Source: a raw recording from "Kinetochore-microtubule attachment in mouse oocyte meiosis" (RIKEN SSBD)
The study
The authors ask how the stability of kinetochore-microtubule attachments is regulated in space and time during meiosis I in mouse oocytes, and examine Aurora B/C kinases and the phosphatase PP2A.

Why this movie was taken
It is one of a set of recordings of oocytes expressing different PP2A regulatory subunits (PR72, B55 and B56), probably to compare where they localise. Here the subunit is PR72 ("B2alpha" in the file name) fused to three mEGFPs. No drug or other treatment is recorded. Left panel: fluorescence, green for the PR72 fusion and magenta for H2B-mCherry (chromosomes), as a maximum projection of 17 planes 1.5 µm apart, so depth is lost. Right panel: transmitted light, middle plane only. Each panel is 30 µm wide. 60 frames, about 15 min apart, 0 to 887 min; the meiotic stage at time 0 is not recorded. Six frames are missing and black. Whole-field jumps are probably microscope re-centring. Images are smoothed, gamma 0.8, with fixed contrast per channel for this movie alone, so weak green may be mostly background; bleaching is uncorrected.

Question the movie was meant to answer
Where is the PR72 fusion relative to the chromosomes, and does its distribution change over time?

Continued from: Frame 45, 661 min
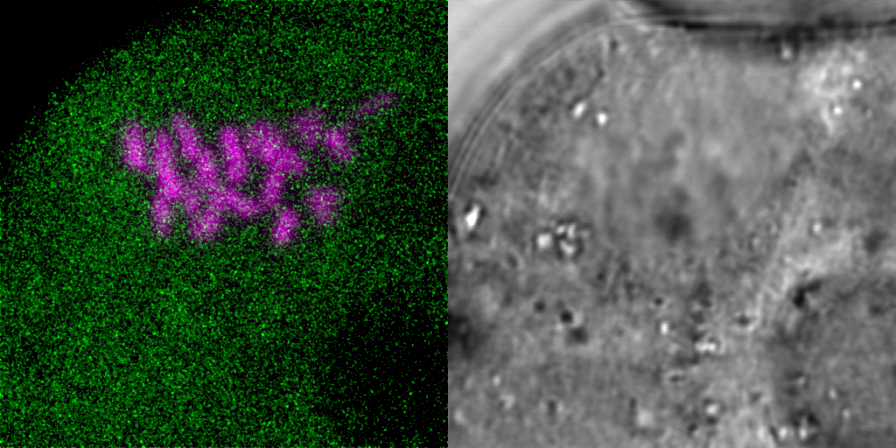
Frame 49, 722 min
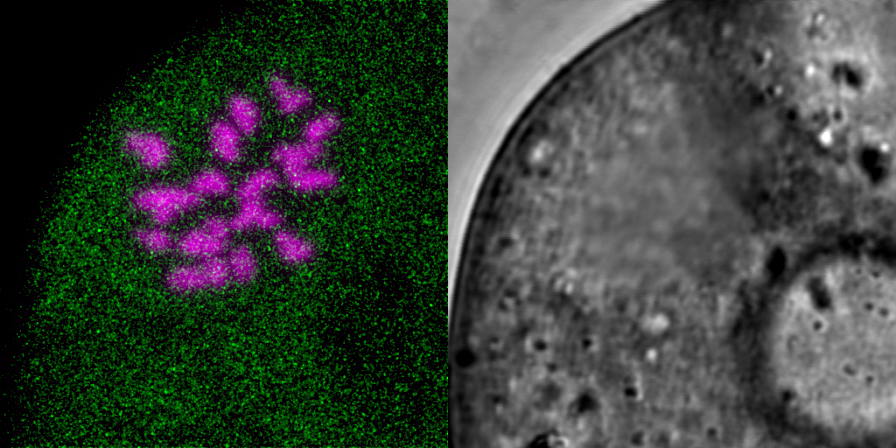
The oocyte remains in prometaphase II, and its chromosomes have lost the loose band seen at 661 min. By 677 min the parallel rods had become more rounded, separated bodies. The group then went from about 18 by 10 µm to about 14 by 14 µm, as the outlying rod near the polar body drew in and others spread sideways. Some 18 to 20 bodies are distinguishable, matching the expected sister-chromatid pairs, but their axes differ and no plate has formed. Unstable attachments could scatter them, but the cell interface also swung round, so turning of the spindle toward the viewer probably contributes.

That interface now looks more convincingly like the polar body's edge: a rounded cell lies beyond it, and faint H2B-mCherry appeared on that side at 692 min. The cell holding the chromosomes curves with a radius of about 20 to 24 µm, too broad for a normal polar body, so it is probably the oocyte. A separate sphere about 12 µm across, sharply outlined, strongly refractile and poor in PR72, is more likely an oil droplet left by injection than a vacuole.

PR72-mEGFP is dimmer again, so its earlier brightening was transient. It stays diffuse, without kinetochore foci even on well-separated chromosomes.

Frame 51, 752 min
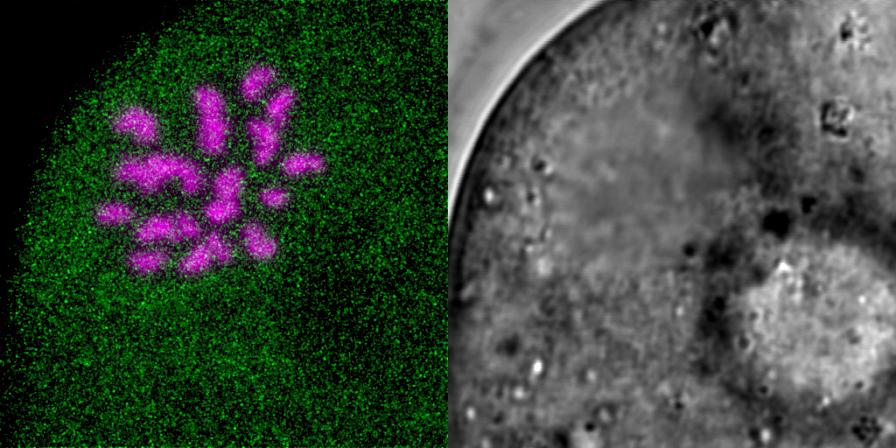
The oocyte is holding its prometaphase II chromosomes in a fairly stable arrangement rather than continuing to scatter them. The group remains about 15 by 14 µm, and most bodies keep the same neighbours from 722 to 752 min while making small local adjustments: the central cluster opened by 737 min, freeing a small round body, and two neighbours then lined up end to end. About 18 to 20 bodies are still distinguishable.

Many peripheral rods now point roughly outward from the centre. That suggests a loose rosette viewed down the spindle axis, with arms spreading outward, which supports turning of the spindle more than loss of attachment as the reason the band disappeared after 661 min. The broad, unstreaked organelle-poor zone fits this view, but projection hides depth, so a metaphase II plate cannot be confirmed. Sister pairs have not visibly split.

PR72-mEGFP remains diffuse. It is slightly weaker on the chromosomes, but in the gaps between them it is as strong as in cytoplasm at the same distance from the cell edge. The wider gaps expose more chromosome ends, yet no paired kinetochore foci appear there.

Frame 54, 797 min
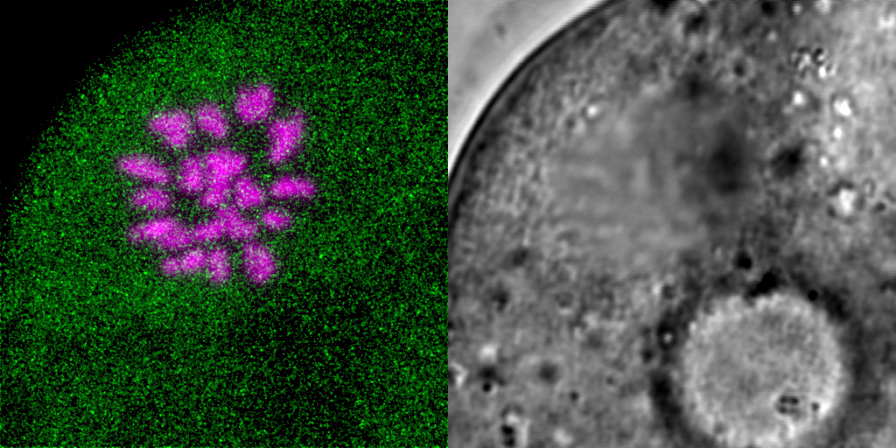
The oocyte is probably bringing its chromosomes into a metaphase II plate viewed nearly end-on. The group drew in from about 15 to 13.5 µm across, mostly by 767 min. Several bodies gathered centrally by 782 min, and a ring of chromosomes, many pointing outward, surrounded them by 797 min. This rosette is more orderly than at 752 min, and short streaks matching several chromosomes now appear in the single transmitted-light plane. Many therefore probably share one depth, as a plate would require, although focus may also have changed.

Balanced pull on sister kinetochores, with outward push on arms, could produce this pattern. Some 17 to 20 bodies are distinguishable and no sisters have visibly split. In other mouse oocytes, cytostatic factor (Emi2) would now hold metaphase II until fertilisation.

PR72-mEGFP is broadly brighter at 797 min, possibly from changed depth. Between the chromosomes it is about as strong as in cytoplasm at the same distance from the cell edge, and there are no persistent kinetochore foci. PR72 thus shows neither visible recruitment nor clear exclusion as this second alignment improves.

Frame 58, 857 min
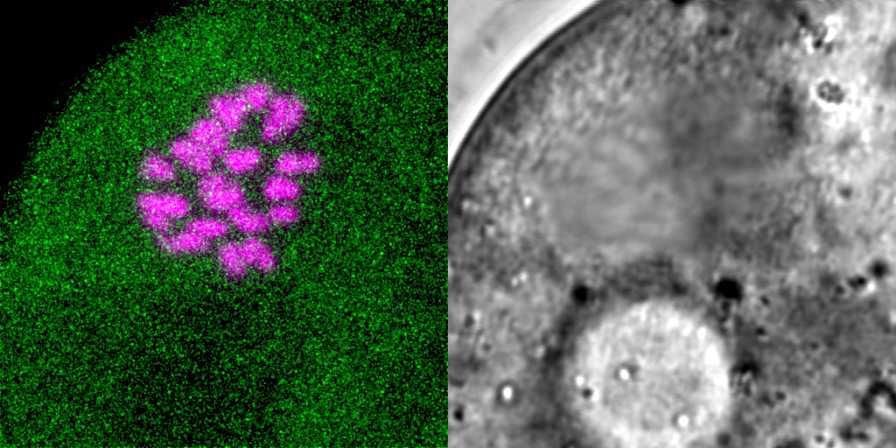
The oocyte appears to be holding its sister-chromatid pairs in a metaphase II-like plate seen nearly end-on, now almost 6 h after anaphase I onset. The group keeps its size (about 12 to 13 µm across) and its rosette. At 842 min this was clearest: an outer ring surrounded about four inner chromosomes, and radial streaks in the single transmitted-light plane matched several of them. That strengthens the plate reading at 797 min. By 857 min chromosomes on the side facing the cell surface overlap in a chain, so slight tilt or local shuffling is likely. No sisters have separated, consistent with, but not proof of, cytostatic arrest.

The probable oil droplet slid about 7 µm past the chromosomes, fastest before 827 min, while they stayed in place. Cytoplasmic flow could carry it while the spindle stays anchored, although rotation of the oocyte about the spindle axis could contribute.

PR72-mEGFP is broadly brighter at 857 min, again possibly a depth effect. It is weak at the droplet, but on and around the chromosomes it is about as strong as in cytoplasm at the same distance from the cell edge, with no persistent kinetochore foci on the aligned chromosomes.

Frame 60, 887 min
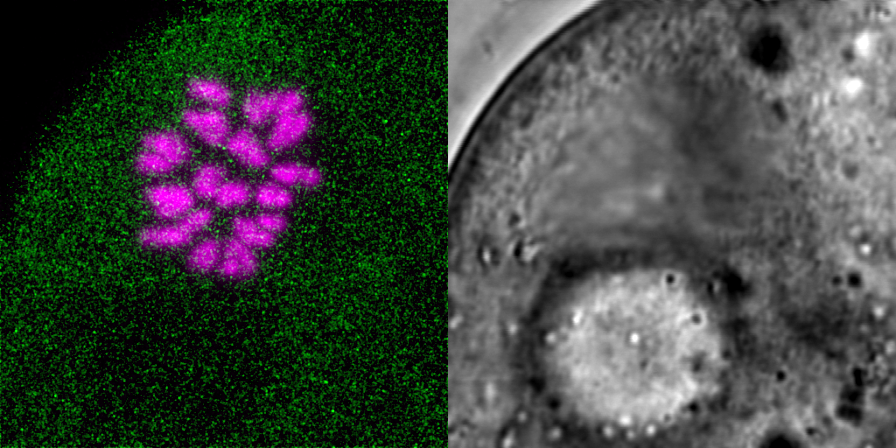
The oocyte still holds its sister-chromatid pairs in a metaphase II-like rosette, more than 6 h after anaphase I onset. The group stays about 12 by 13 µm, and the chain seen at 857 min on the side facing the cell surface opened by 872 min, supporting slight tilt or local shuffling over loss of alignment. Some 18 to 20 bodies remain distinguishable, and no sister sets have separated. That fits cytostatic arrest, with attached chromosomes still jostling in a dynamic spindle.

The probable oil droplet moved about 2 µm toward the chromosomes and now borders their edge in projection without displacing them, as a mechanically stable spindle would allow, although they may lie at different depths.

PR72-mEGFP is dimmer again, so its brightening at 857 min was transient. It stays diffuse, and around the chromosomes it is no weaker than in nearby cytoplasm and stronger than deeper in the oocyte, a gradient that depth and the droplet could create. Across the recording, its clearest redistribution was entry into the nuclear space at envelope breakdown; no persistent kinetochore foci formed in either division, unlike the localisation known for B56. Weak signal cannot rule out small bound pools.

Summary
A mouse oocyte divides by breaking down its nucleus, condensing its bivalents, sorting them on a spindle and separating homologues unequally. It then aligns sister-chromatid pairs and waits for fertilisation. PP2A's regulatory subunits direct its activity to particular sites; B56 is known to take it to kinetochores.

Here the germinal vesicle was intact at 0 min and broke down between 15 and 30 min. The bivalents compacted by 60 min, separated by 180 min and formed an oblique band by 210 min. They spread along the presumed spindle axis until about 301 min, then drew together by 406 min. The spindle turned toward the viewer, showing 20 bivalents at 481 to 496 min. Anaphase I probably began by 511 min, with a polar body forming by 526 min. The packed chromosomes reopened at 616 min and formed a metaphase II-like rosette by about 797 min, held to 887 min without sister separation.

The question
The movie answers this largely. PR72-mEGFP was mostly cytoplasmic and largely excluded from the nucleus at 0 min, then entered the former nuclear space by 30 min, its clearest redistribution, with a brief excess beside the chromatin. From 45 to 256 min it was some 10 to 25% weaker on and among the chromosomes than in the cytoplasm. From 271 to 436 min this deficit was confined to the chromosomes or absent; it was clear across the whole group in the end-on view at 481 to 511 min. In the later rosette (722 to 887 min) the zone around the chromosomes was no weaker than nearby cytoplasm. No persistent kinetochore foci appeared, even on isolated chromosomes at 301 min or end-on at 496 and 887 min. Both cells contained signal at 526 min, without clear furrow enrichment.

In a companion B56 recording, foci stood out clearly at bivalent ends in prometaphase and metaphase I, so strong kinetochore recruitment of PR72 would have been visible. Weak signal, projection and background could still hide small bound pools, and overall brightness changes are unreliable.

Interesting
The first polar body was at least 24 µm across as it formed at 526 min, similar to protrusions of about 22 and 26 µm in two companion oocytes, so the division need not have been unusually symmetric. The later rosette lies in a cell whose edge curves with a radius of about 20 to 24 µm, so it is probably in the oocyte. I am moderately sure of this. Whole-oocyte 3D imaging with a membrane dye would settle it.

The bivalents spread from about 12 to 15 µm between 256 and 301 min, then recovered. This could reflect unstable attachments being corrected, or spindle lengthening or tilt. I am fairly sure of the projected change and unsure of its cause. Kinetochore and spindle-pole labels would distinguish these.

A PR72-poor refractile sphere about 12 µm across slid past the chromosomes by 857 min without displacing them. A similar sphere sits in all four companion oocytes examined, so it is probably an oil droplet from the injection rather than a vacuole. The spindle may be anchored against cytoplasmic flow, but the depths may differ; confidence is low. 3D tracking with and without Arp2/3 inhibition would test this.

